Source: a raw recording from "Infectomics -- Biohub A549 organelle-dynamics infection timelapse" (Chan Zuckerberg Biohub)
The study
Live A549 human lung adenocarcinoma cells carrying fluorescent reporters were imaged in 3D over time on Mantis, a combined label-free and light-sheet microscope, under three conditions: uninfected, Zika virus (MOI 5) and dengue virus (MOI 5). The collection pairs label-free and fluorescence images of organelle dynamics during infection.

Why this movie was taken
It is one of 81 fields from the Zika well, not chosen for what it shows, and may be uneventful. Left panel: fluorescence, green = CAAX-mScarlet (plasma membrane), magenta = H2B-IFP (nucleus). Right panel: label-free phase of the same field, one plane. No channel reports which cells are infected. 11 frames, 120 min apart, from 5 h to 25 h after infection (taking the archive's 'hours post perturbation' as the first frame); 0.260 µm per pixel. Fluorescence is a projection that may not span the cells' whole depth, shown at gamma 0.7 with fixed contrast; the brightest parts can saturate. Bleaching, drift and focus are uncorrected. Events shorter than 2 h can be missed. Fields of one well can overlap, so they are not independent replicates.

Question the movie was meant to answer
How, if at all, do the cells' membranes, nuclei, shape and number change between 5 h and 25 h after Zika virus was added, and does this differ from uninfected and dengue wells?

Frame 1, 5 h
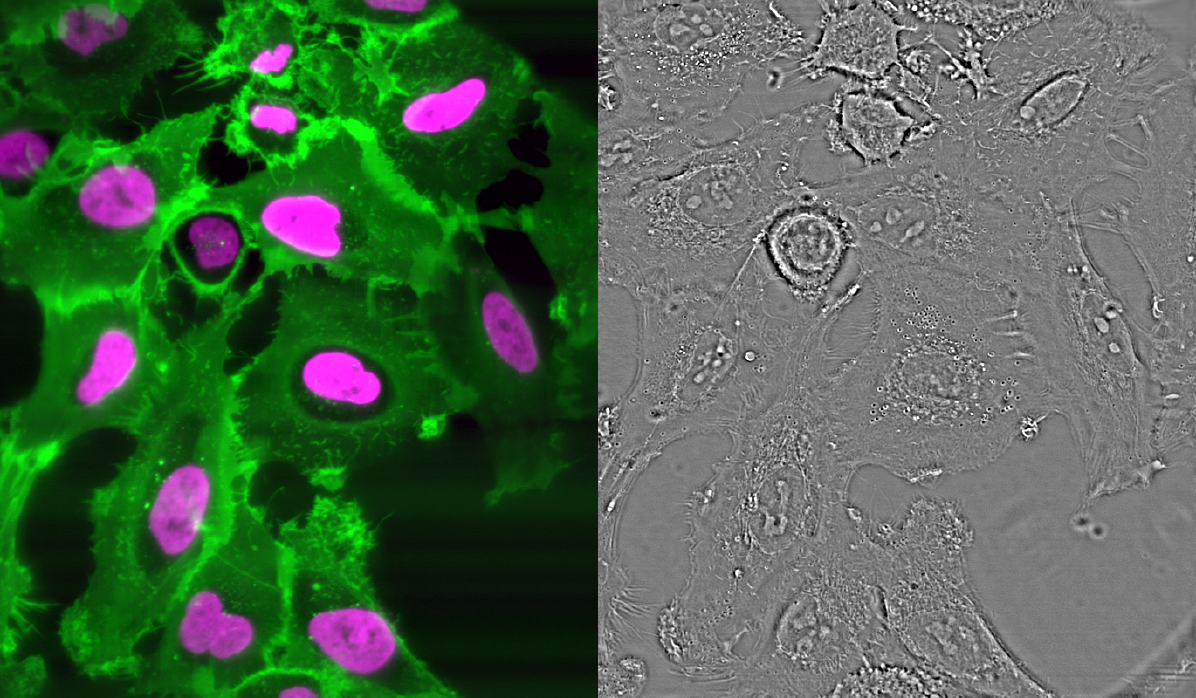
These A549 cells are a spreading, motile epithelial line. CAAX-mScarlet, anchored by its lipid tail, outlines the plasma membrane with its ruffles and fine protrusions, while H2B-IFP, built into nucleosomes, reports chromatin. The experiment asks how Zika alters this routine of adhesion, migration and division. In other work, Zika enters by endocytosis, translates its RNA genome at the ER and remodels ER membrane into replication sites, with shape change or death usually coming much later. At MOI 5 most cells should have met virus, but nothing here shows which are infected.

At 5 h the population looks largely healthy. Most cells lie flat and overlap at ruffled, filopodia-rich margins, leaving open substrate to spread into. Their nuclei are smooth or gently notched, and phase shows clear nucleoli and granules clustered around them, with no obvious large vacuoles. H2B level varies widely between cells, probably from unequal reporter expression.

The cell cycle appears to be running: two neighbouring cells with small, compact, bright chromatin and rough, contracted bodies are probably daughters just leaving mitosis. Nearby, one cell has rounded up around a dim, still-bounded nucleus; it could be preparing to divide or losing adhesion, and later frames should help decide.

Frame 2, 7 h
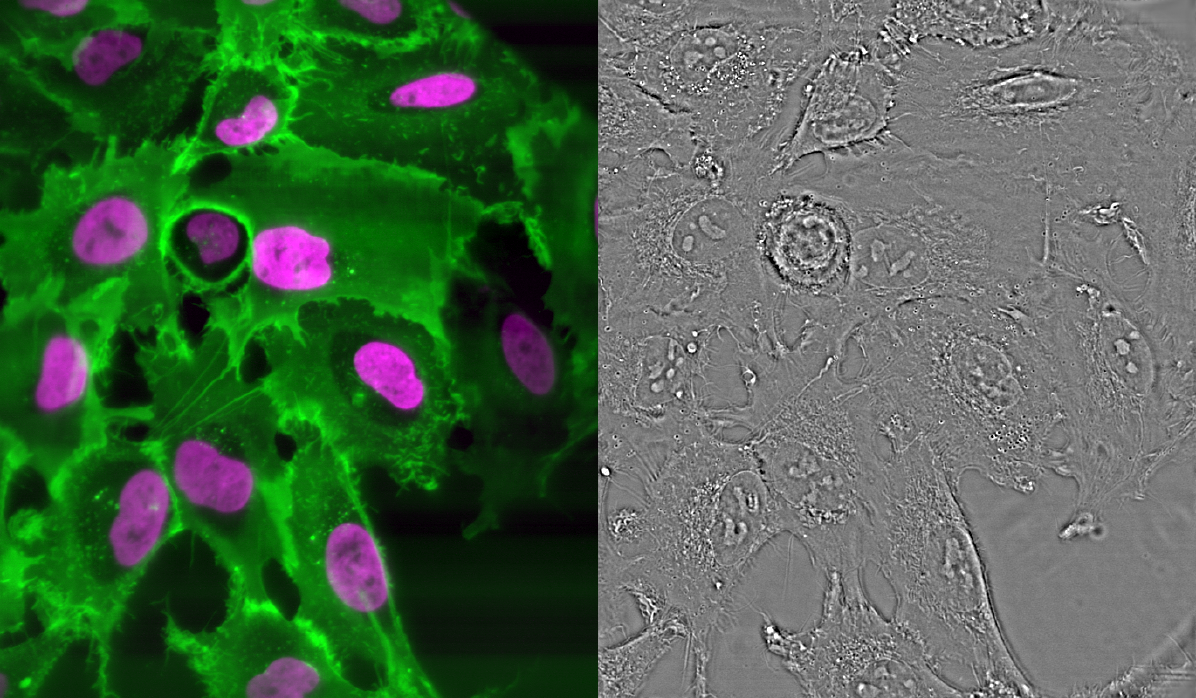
The cells spend this interval crawling and rearranging, with no clear sign of damage attributable to virus. The cell with the two-lobed nucleus has migrated about 39 µm between its neighbours into space previously covered by an elongated cell, whose process has withdrawn. Its nucleus is now less deeply notched, probably as forces on it shifted during migration. Straight CAAX-labelled threads across its thin lamella could be retraction fibres or a neighbour's overlapping protrusions. Nucleoli and perinuclear granules persist.

One of the presumed daughters has a bean-shaped nucleus, grown from about 100 to 160 µm², in a flatter body, fitting chromatin decondensation and respreading after mitosis; I cannot securely trace the other. Typical H2B brightness falls by about a third across the field, and by a similar amount in uninfected fields, so this is probably bleaching or acquisition, not infection, and only the nuclear growth carries the argument for decondensation.

The rounded cell remains round, with an intact, dim nucleus and no condensed chromosomes. Two hours like this makes normal mitotic entry less likely and favours detachment, stress or possibly enclosure by a neighbour.

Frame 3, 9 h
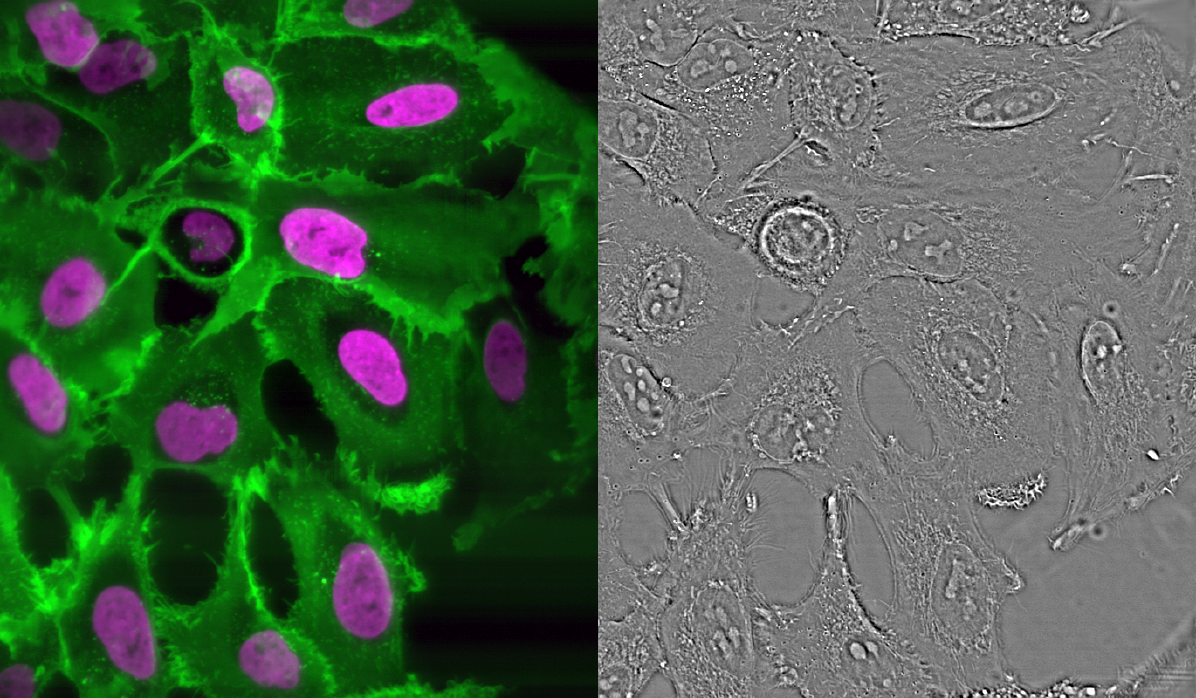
Traction between migrating cells is pulling this sheet apart in places, with no visible cell death or division. The cell once beside the two-lobed nucleus has travelled about 30 µm away, while the cell with that nucleus has edged about 13 µm the other way. Bare substrate now separates them, bridged by tapered, CAAX-rich strands where adhesions probably still hold. The straight threads across its lamella have gone, so they were transient protrusions or fibres. The CAAX puncta seen at its nuclear notch since 5 h are now more conspicuous, probably endosomal or Golgi membrane near the centrosome, which is routine trafficking rather than a specific infection sign.

The rounded cell persists after four hours, its dim nucleus now more indented but not condensed, making ordinary mitosis still less likely. Neighbouring membrane hugs it, but the bright nucleus that abutted it has moved away. Engulfment remains possible, but one projection cannot distinguish it from a low-CAAX cell nestled among others.

Elsewhere, nucleoli and granules look unchanged, and additional nuclei at the upper left edge probably belong to cells entering the field.

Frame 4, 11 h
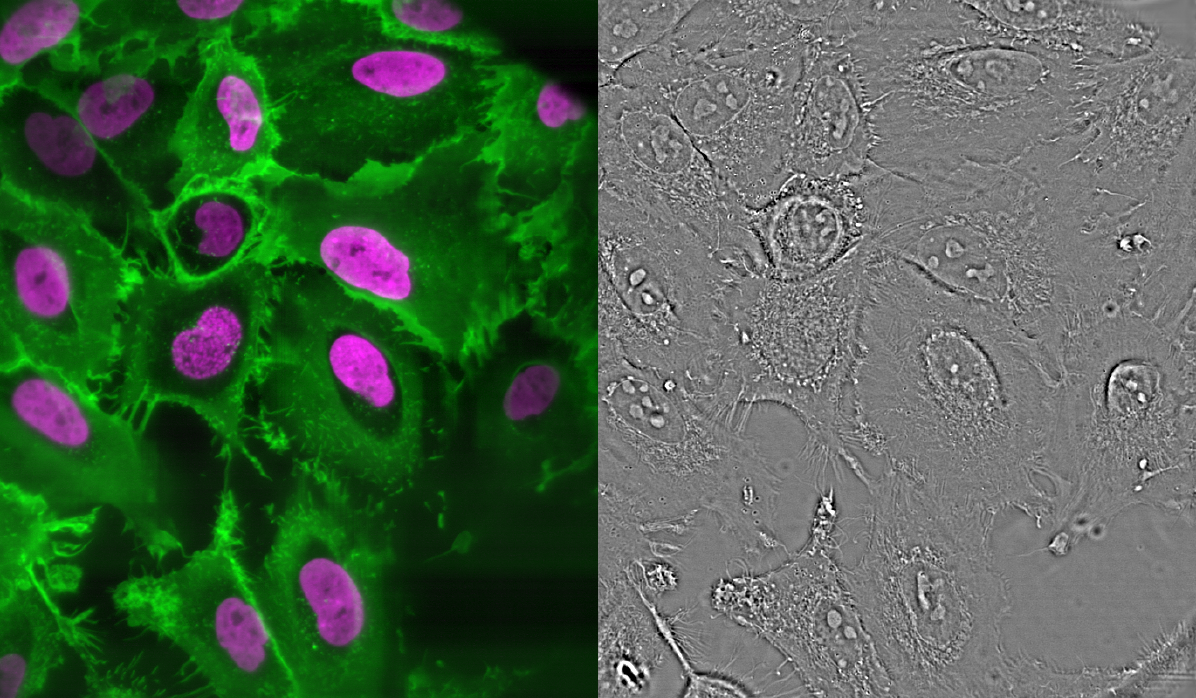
The cell with the two-lobed nucleus appears to be entering mitosis. Its H2B has changed from smooth to coarsely speckled across a still-bounded nucleus, as expected when condensin compacts chromatin in early prophase. The nucleoli visible in phase at 9 h can no longer be made out, fitting shutdown of ribosomal transcription. The body has drawn in, leaving retraction fibres anchored to the substrate and neighbours, and the CAAX puncta clustered at its notch are now sparse and scattered, perhaps as the Golgi disperses. Early death or stress could also coarsen chromatin, so the next frame is the test. If this is division, Zika exposure has not blocked this cell's entry, although its infection status is unknown.

The rounded cell keeps its dim, indented, uncondensed nucleus after six hours, which now argues strongly against mitosis. Elsewhere, cells keep migrating. A cell near the lower left has lost its spread area. Retraction fibres cross the ground it left, and a smooth, rounded body with taut processes is cut by the lower edge there, so it probably contracted or rounded up as it left view. With no nucleus visible and no blebs, I cannot call this division or death.

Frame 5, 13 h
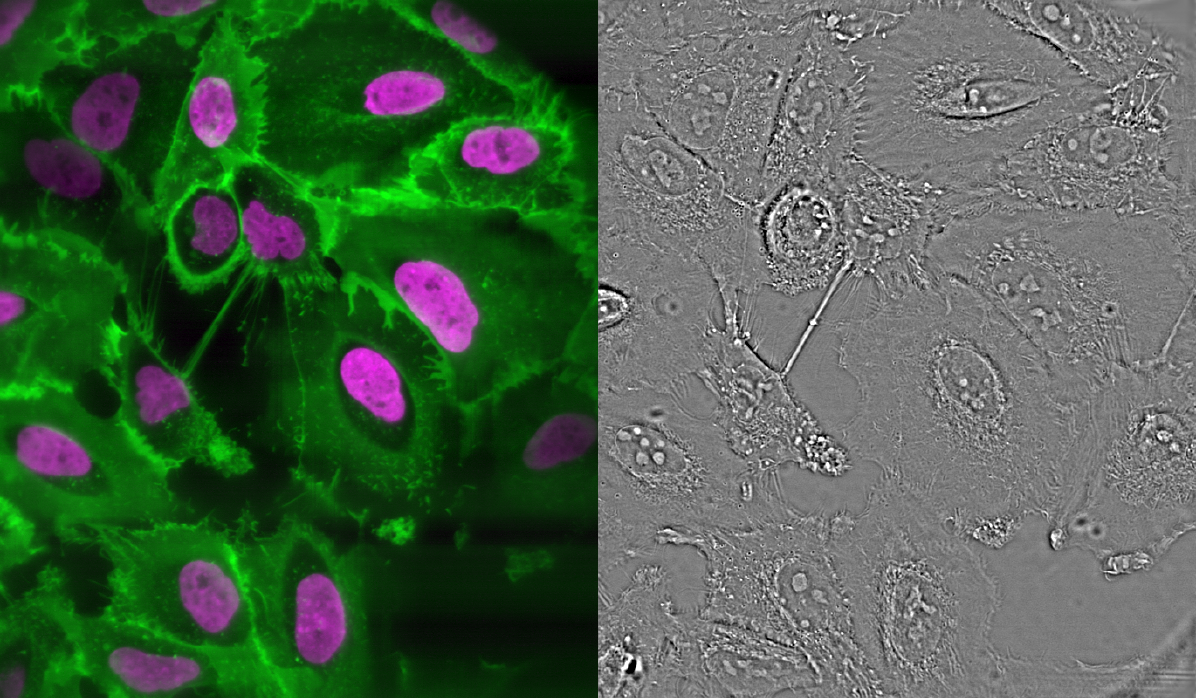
The cell with speckled chromatin has divided, which settles the 11 h question in favour of prophase rather than early death. Where it lay there is now bare substrate, flanked by two smaller cells with similar, fairly dim H2B. Their lobed nuclei have lost the coarse speckling, fitting chromatin decondensation inside newly rebuilt envelopes. Condensation, segregation and much of the respreading therefore fit within two hours, although metaphase and anaphase fell between frames.

A taut, CAAX-labelled strand joins the pair and carries a small bead partway along in phase, so it is probably the intercellular bridge with its midbody, not yet severed. The daughters are spreading in opposite directions, the lower one with a ruffled far end; in other cells, such traction affects when abscission occurs. At least this cell completed chromosome segregation 13 h after virus was added, but its infection status remains unknown.

The rounded cell, now pressed against one daughter, keeps its indented, uncondensed nucleus, while phase shows prominent droplets or vesicles around it, perhaps reflecting stress.

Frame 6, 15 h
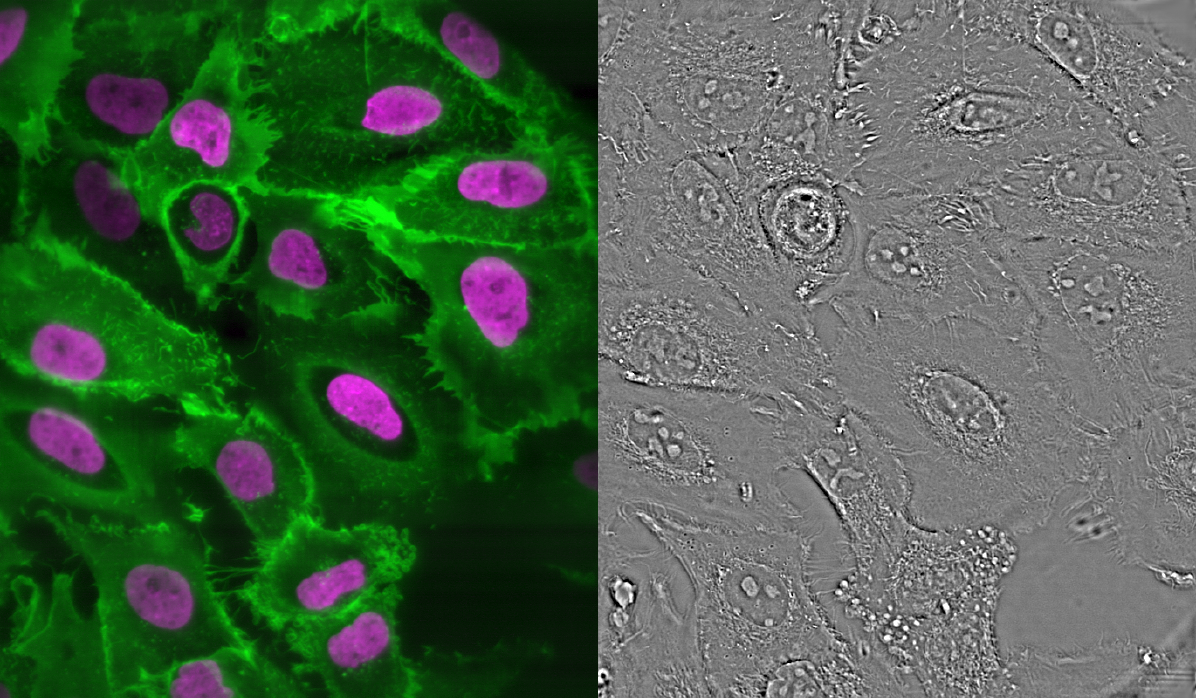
The daughters have moved from late division into early interphase. Both nuclei have lost most of their lobes, and discrete nucleoli are clear in the upper daughter, fitting continued envelope smoothing and restored ribosomal transcription. Their bridge is no longer visible, so abscission has probably occurred within two hours, although spreading neighbours could hide a remnant. A cell with many CAAX-labelled dorsal protrusions has advanced from the left and, with the respreading daughters, covered most of the gap.

A second division probably happened lower down: where one nucleus of about 280 µm² lay, there are now two of about 175 µm² with similar label, in rough, contracted bodies with vesicle- or bleb-rich margins. Mitosis itself fell between frames, so a cell crawling in remains possible.

The rounded cell has freed itself from the daughter and drawn out a short tail. Its nucleus is C-shaped again, much as at 9 h, with faint chromatin specks and CAAX puncta in the hollow. In other work, Zika replication vesicles gather on one side of the nucleus in A549 cells (PMC13288479), and such a cluster could press on it. But this cell was already round at 5 h, so stress or crowded internal membranes are equally plausible.

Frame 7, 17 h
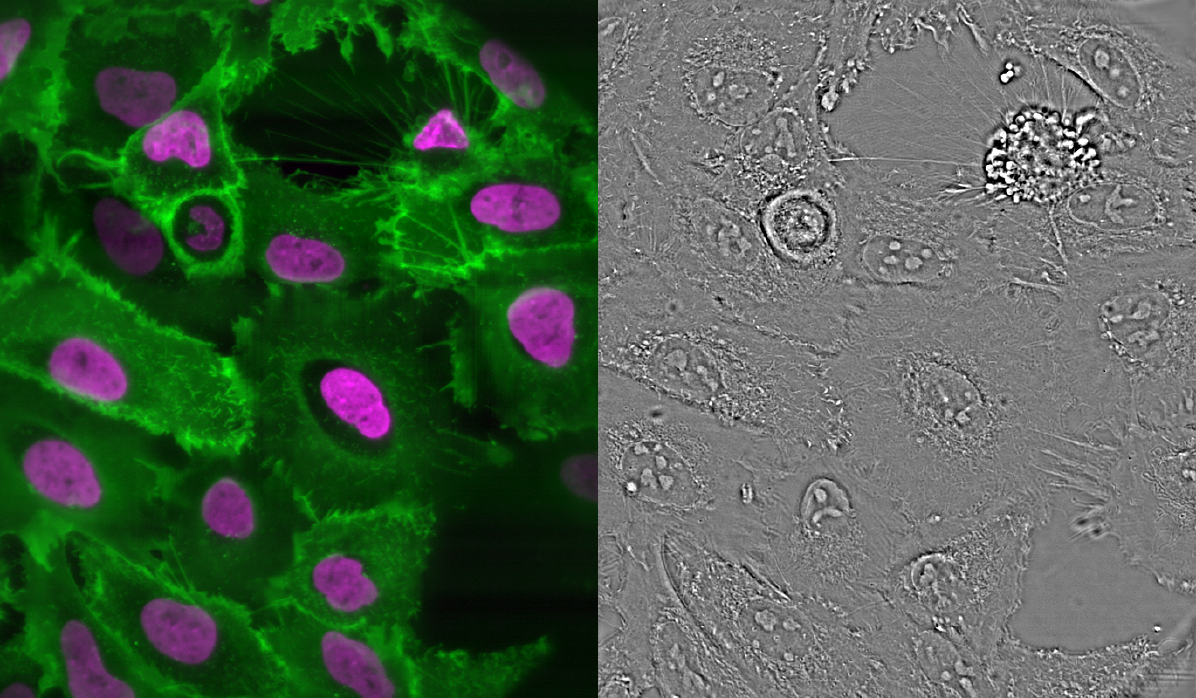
The large, flat cell at the upper right has lost most of its spread area, and early apoptosis is the leading reading. Its lamella has pulled back to bare substrate, leaving CAAX-labelled retraction fibres where adhesions held, while phase shows a compact body crowded with blebs, as when actomyosin pushes membrane off a weakened cortex. Its H2B is now a small, angular mass of about half its former area, fitting chromatin collapse, although it is no brighter on average, so part of the nucleus has probably lifted above the imaged slab. Mitotic rounding also leaves fibres, but this angular mass has no clear plate or paired sets; fragmentation or respreading should decide. In other work Zika can kill A549 cells, but one cell of unknown infection status cannot implicate the virus.

The two small lower cells have flattened, lost their vesicle-rich margins and moved apart, strengthening the case that they are daughters re-entering interphase. The upper daughter of the earlier division has spread further, with distinct nucleoli.

The rounded cell has lost its tail. Its hollowed nucleus shows about half the area and less than half the total H2B it had at 15 h; a living nucleus should not lose that much chromatin, so the cell has probably shifted in depth rather than shrunk.

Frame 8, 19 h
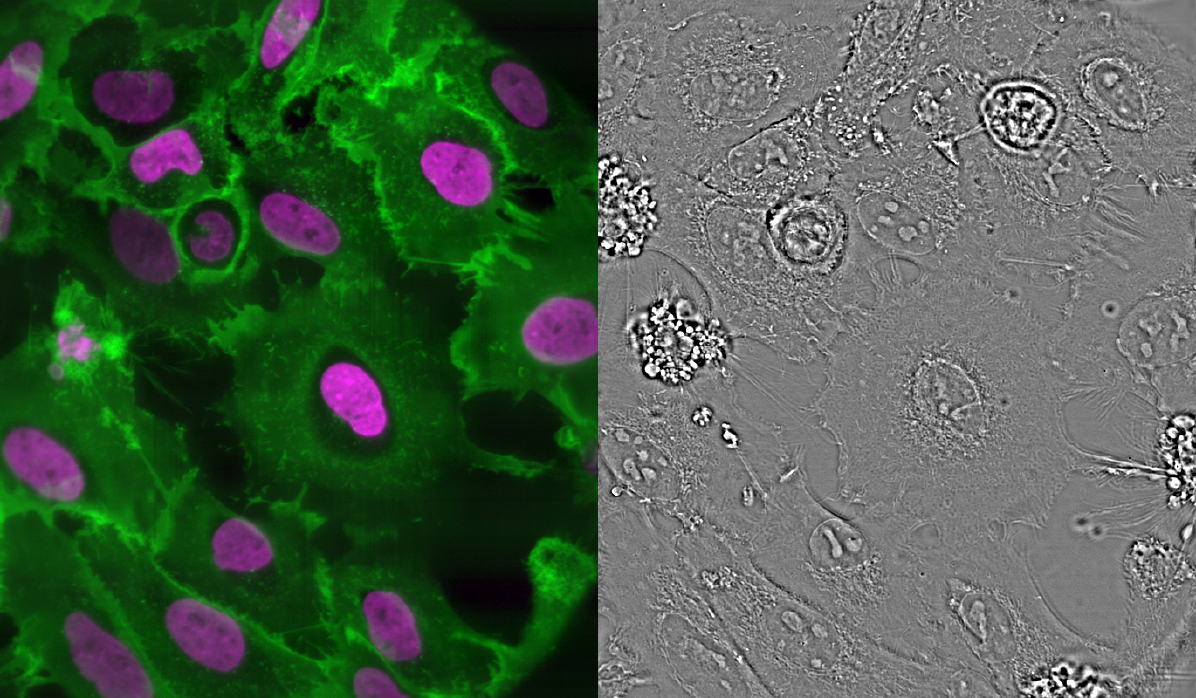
Cell death is now spreading beyond one cell. The flat cell with many dorsal protrusions on the left has collapsed within two hours: its smooth nucleus has become small H2B clumps, its CAAX membrane is bunched around them, and phase shows a heavily blebbed body with retraction fibres over newly bare substrate. Fragmented chromatin plus blebbing strongly favours apoptosis, in which caspases activate actomyosin contraction and nuclear breakdown. Similar blebbed bodies sit at the left, right and lower edges, but their nuclei are mostly out of view.

The blebbing cell from 17 h has not visibly respread. Probably its remnant is the round phase body nearby, which has no matching compact H2B, so it may have lysed or lifted above the imaged slab. Neighbours have spread across its former territory. The long-rounded cell's nucleus regains area and H2B signal together, fitting a shift in depth.

At this hour three uninfected fields show no such whole-cell collapse, while another Zika field and the dengue field do, which favours a virus-associated effect over light damage alone. Yet 19 h is early: in other work, Zika-infected A549 cells at MOI 1 showed no apoptosis signal at 24 h and died from about 48 h (PMC6912272). Many neighbours keep intact nuclei and nucleoli.

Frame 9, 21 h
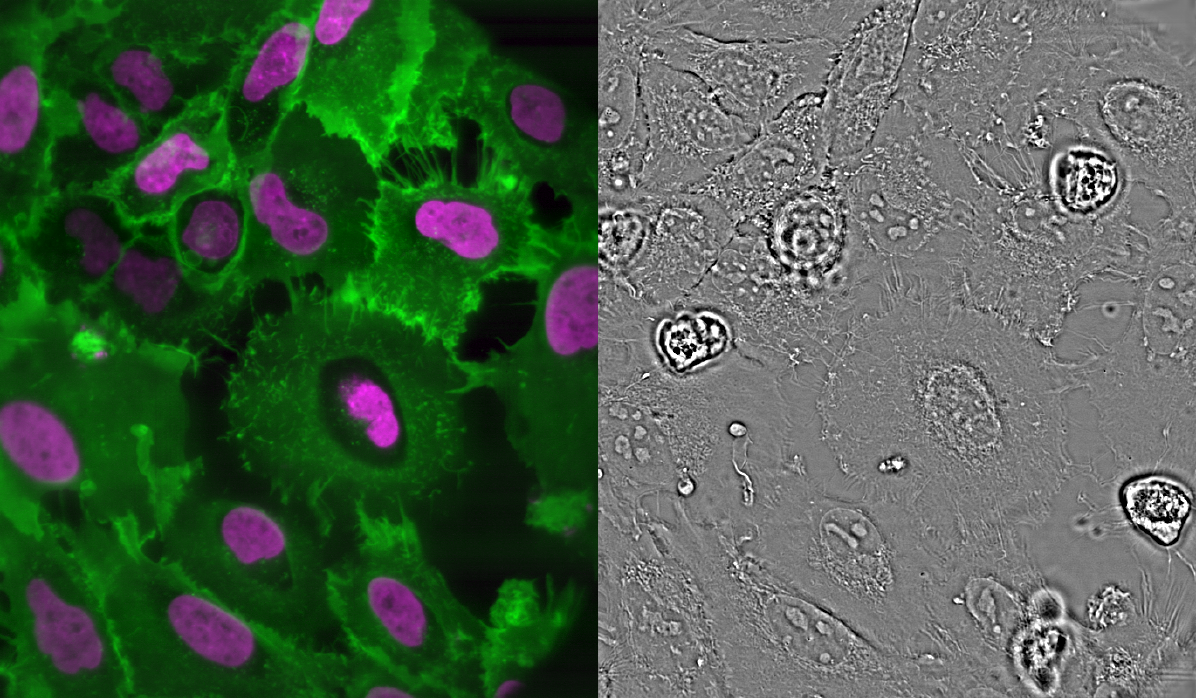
The large central cell's nucleus is changing abruptly. Its smooth H2B mass is now smaller and frayed along one side, and about a third of its H2B signal has gone while most neighbours keep theirs. Simple compaction would make the remaining chromatin brighter, but it is dimmer, so part of the nucleus has probably been pushed out of the imaged slab or has lost chromatin. The CAAX-poor oval around it is scarcely larger than at 19 h, but phase granules now fill it and nucleoli are no longer clear. The cell remains flat; early mitosis, nuclear rupture and early death stay open.

Two more divisions have probably finished. The dim nucleus beside the long-rounded cell has been replaced by two smaller, lobed ones with a similar total H2B. At upper left, two small, equally labelled nuclei lie where one larger nucleus was, though there arrival from outside is harder to exclude.

The left apoptotic cell has gone from blebbed to a compact, refractile body with little H2B or CAAX left, fitting late apoptosis; a neighbour has spread over its ground. The other refractile bodies persist, but I see no new collapse. The long-rounded cell's nucleus looks full and brighter, probably at a different depth. To its right, one cell bends its nucleus around clustered CAAX puncta while the next contracts, leaving retraction fibres.

